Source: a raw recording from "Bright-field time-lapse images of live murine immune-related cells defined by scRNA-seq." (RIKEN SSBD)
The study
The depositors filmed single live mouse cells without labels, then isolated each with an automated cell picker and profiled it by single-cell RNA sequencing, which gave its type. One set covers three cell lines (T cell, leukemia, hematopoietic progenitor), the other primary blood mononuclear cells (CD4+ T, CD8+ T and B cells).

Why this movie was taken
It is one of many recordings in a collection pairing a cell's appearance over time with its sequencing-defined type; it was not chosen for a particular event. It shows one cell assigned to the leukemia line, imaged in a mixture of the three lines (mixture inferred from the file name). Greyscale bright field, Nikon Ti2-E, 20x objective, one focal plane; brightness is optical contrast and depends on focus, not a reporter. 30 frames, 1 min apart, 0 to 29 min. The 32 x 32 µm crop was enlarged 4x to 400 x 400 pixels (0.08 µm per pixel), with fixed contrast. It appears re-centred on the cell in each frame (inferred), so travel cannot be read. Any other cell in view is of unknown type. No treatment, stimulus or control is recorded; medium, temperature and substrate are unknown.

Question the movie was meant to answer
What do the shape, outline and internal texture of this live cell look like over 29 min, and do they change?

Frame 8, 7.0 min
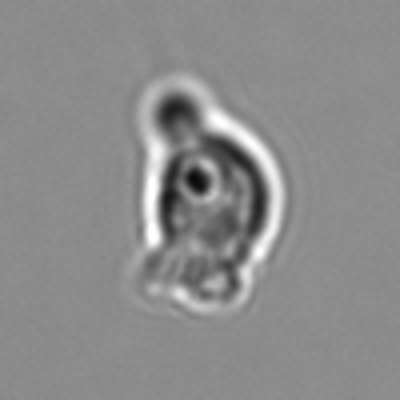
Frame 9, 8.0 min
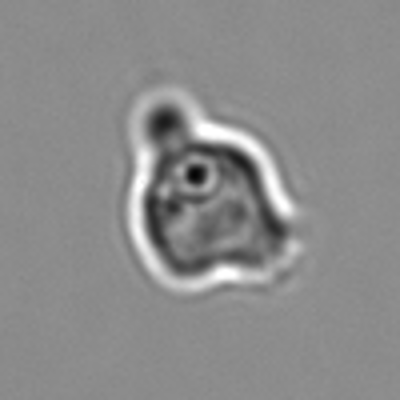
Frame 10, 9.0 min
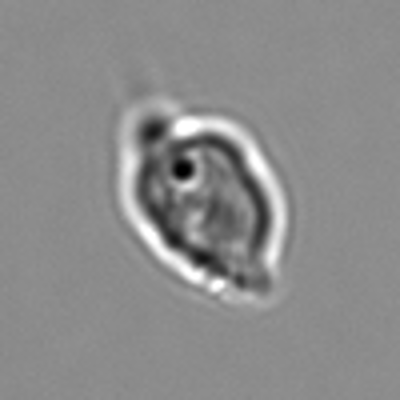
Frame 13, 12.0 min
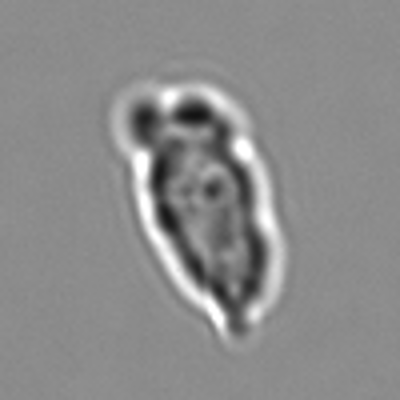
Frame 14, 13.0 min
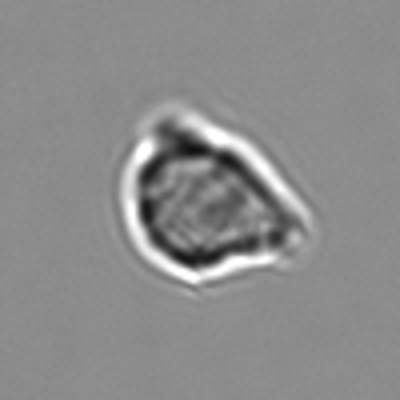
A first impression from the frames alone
The trailing strands may record the travel direction that re-centring removed. Frames: a faint streak runs outward from the knob, traceable from 7 min, clear at 9 min and clearest at 28-29 min, where it may split into two or more lines. It crosses the optical fringes and turns with the knob. Known: retraction fibres of adherent migrating leukocytes form behind the cell, in line with recent travel. Inference: if these are retraction fibres, the knob is the rear, the ruffling pole is the front, and the cell is anchored at least intermittently at its rear. The crop alone cannot give this. A flow-drawn membrane tether or a filopodium-like process is not excluded.

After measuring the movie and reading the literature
Leukemia cell's faint strand trails behind its path
In one leukemia cell a faint strand points back along the way the cell came, as shown by recovering the cell's path from the background, but it comes and goes, was not seen in three other crawling leukemia cells, and has not been shown to be attached to the dish.

What could not be tested comes first: these crops do not show whether the strand is membrane or touches the dish, and this movie has no debris to exclude medium flow directly.

What is seen is a crawling leukemia cell whose knob is its rear. A background pattern of about one grey level slides across the re-centred crop as the cell moves. Registering it gives a self-consistent shift in 29 of 29 steps; a round T cell on another plate comes out as stationary (0.3 um net). In another movie specks follow the shifts in 4 clear pairs, one less exactly. The recovered path runs 91 um net in 29 min. The knob lies within 25 degrees of straight behind in 25 of 25 five-minute windows, although in 4 of 26 larger single steps it does not lie behind. The reader's proposed refutation, no travel or travel toward the knob, therefore fails. In three other leukemia cells the smooth lobe also trails, in 16/16, 21/21 and 12/14 windows.

The streak is real but intermittent. It beats all 1200 background placements in 9 of 30 frames, none among the first seven, and is strongest at 29 min. In 11 streak frames it lies 6 degrees on average from reverse travel and turns with the path. It follows the knob axis equally well, so it adds little direction beyond the knob. The apparent splitting is more like the fringes of one out-of-focus line.

The strand is not a general travel record. The cell had travelled 17 um net before it appeared, and three other crawling leukemia cells show none by a score that finds it here in 14 of 27 frames.

Anchoring is only weakly supported. The knob stalls in 6 of 29 steps and the front pole in none. The clearest pause, 17 to 20 min, ends with an 8.9 um knob jump. But the body moves away from the stalled knob in only 3 of 6 stalls and moves back in 2; streak strength is unrelated to knob movement; and successive strand lines shift sideways nearly as much as the knob. A trailing, unattached process remains a serious rival.

The record says nothing of this and no source paper was found. The nearest opened paper, PMC2808253, shows leukemic T cells whose drug-lengthened uropod stays attached while the body advances, then retracts. What is left is one untreated mouse example, plus the useful fact that travel can be recovered from these crops.

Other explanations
Shares of the strand's identity, with an attached, self-laid fibre at 55%.
1) Unattached trailing filament or stiff uropod process (30%): fits the knob axis as well as the path (7.8 v 6.3 deg), moves sideways with the knob, and is unrelated to stalls. Against: none decisive.
2) Tether drawn by medium flow (5%): would also lie behind a drifting cell. Against: winding, stop-and-go path, ruffling front. Flow is untested in this movie, which has no debris; in plate 3 specks stay with the background in 4 clear pairs (0.18-0.3 um error), but one f19-20 speck missed by about 18 display px, 1.5 um, and automated pairs had larger, probably mismatched, errors.
3) Optical spike of the knob, or of pattern or compression (10%): against, same knob has no streak in f1-7 and the pattern slides while the streak stays with the knob. A fixed-pattern patch did give a false hit under the immobile T cell.
Separate rival, for the path: stage or crop drift taken as travel (2%): the round T cell moves 0.3 um net, though on another plate; cells go in different directions.

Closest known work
NEAREST: PMC2808253 (opened, passages): human leukemic CCRF-CEM T cells on ICAM-1; under a ROCK inhibitor the uropod becomes a tail that stays attached while the ruffling body goes forward, then usually retracts. Same: leukemic cell, ruffling front, rear hold and release. Differs: drug-treated, human, thick tail rather than a faint strand. Left as new: only an untreated mouse example with an intermittent strand, and the recovery of travel from re-centred crops.
PMC7010256 (opened, passages): chronic lymphocytic leukemia cells with leading edge and uropod; same polarity, no retraction fibres in the passages read.
PMC10431918 (opened, passages): delayed uropod detachment and elongation in neutrophils.
PMC12887596 (opened, passages): retraction fibres and migrasomes behind amoeboid Dictyostelium; other organism, fluorescent.
PMC8230032, PMC4928115 (not opened, abstracts): neutrophil tethers under flow; a breaking tether gives a forward jump.
PMC9786993 (not opened, abstract): retraction fibres are left in the wake of migrating cells.

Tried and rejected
First streak null crossed the cell, replaced by a clean-background null. Generic outline scan exceeded 2 in only 3/30 frames of the positive movie, replaced by a rear-aligned score. Round T cell hits near 108 deg were a blurred stationary background patch. Automated debris matching mostly mispaired, replaced by local-minimum matching. Poorly registered steps in plate11_13 and plate5_32 (ratio <=1.5) were dropped. My earlier reading that the body creeps forward in every knob stall was wrong. No conclusive deposited trail in the mosaic.
PROCESSING: 4x bicubic enlargement, contrast scaling and re-centring were considered. They cannot make a streak that sits behind one knob and is absent in its first seven frames; no averaging or projection was recorded. Enlargement and defocus could make one line look like two. Re-centring removed the travel and is undone here; the pattern may be fixed to camera or dish, and the path is true only if the stage returns each minute.

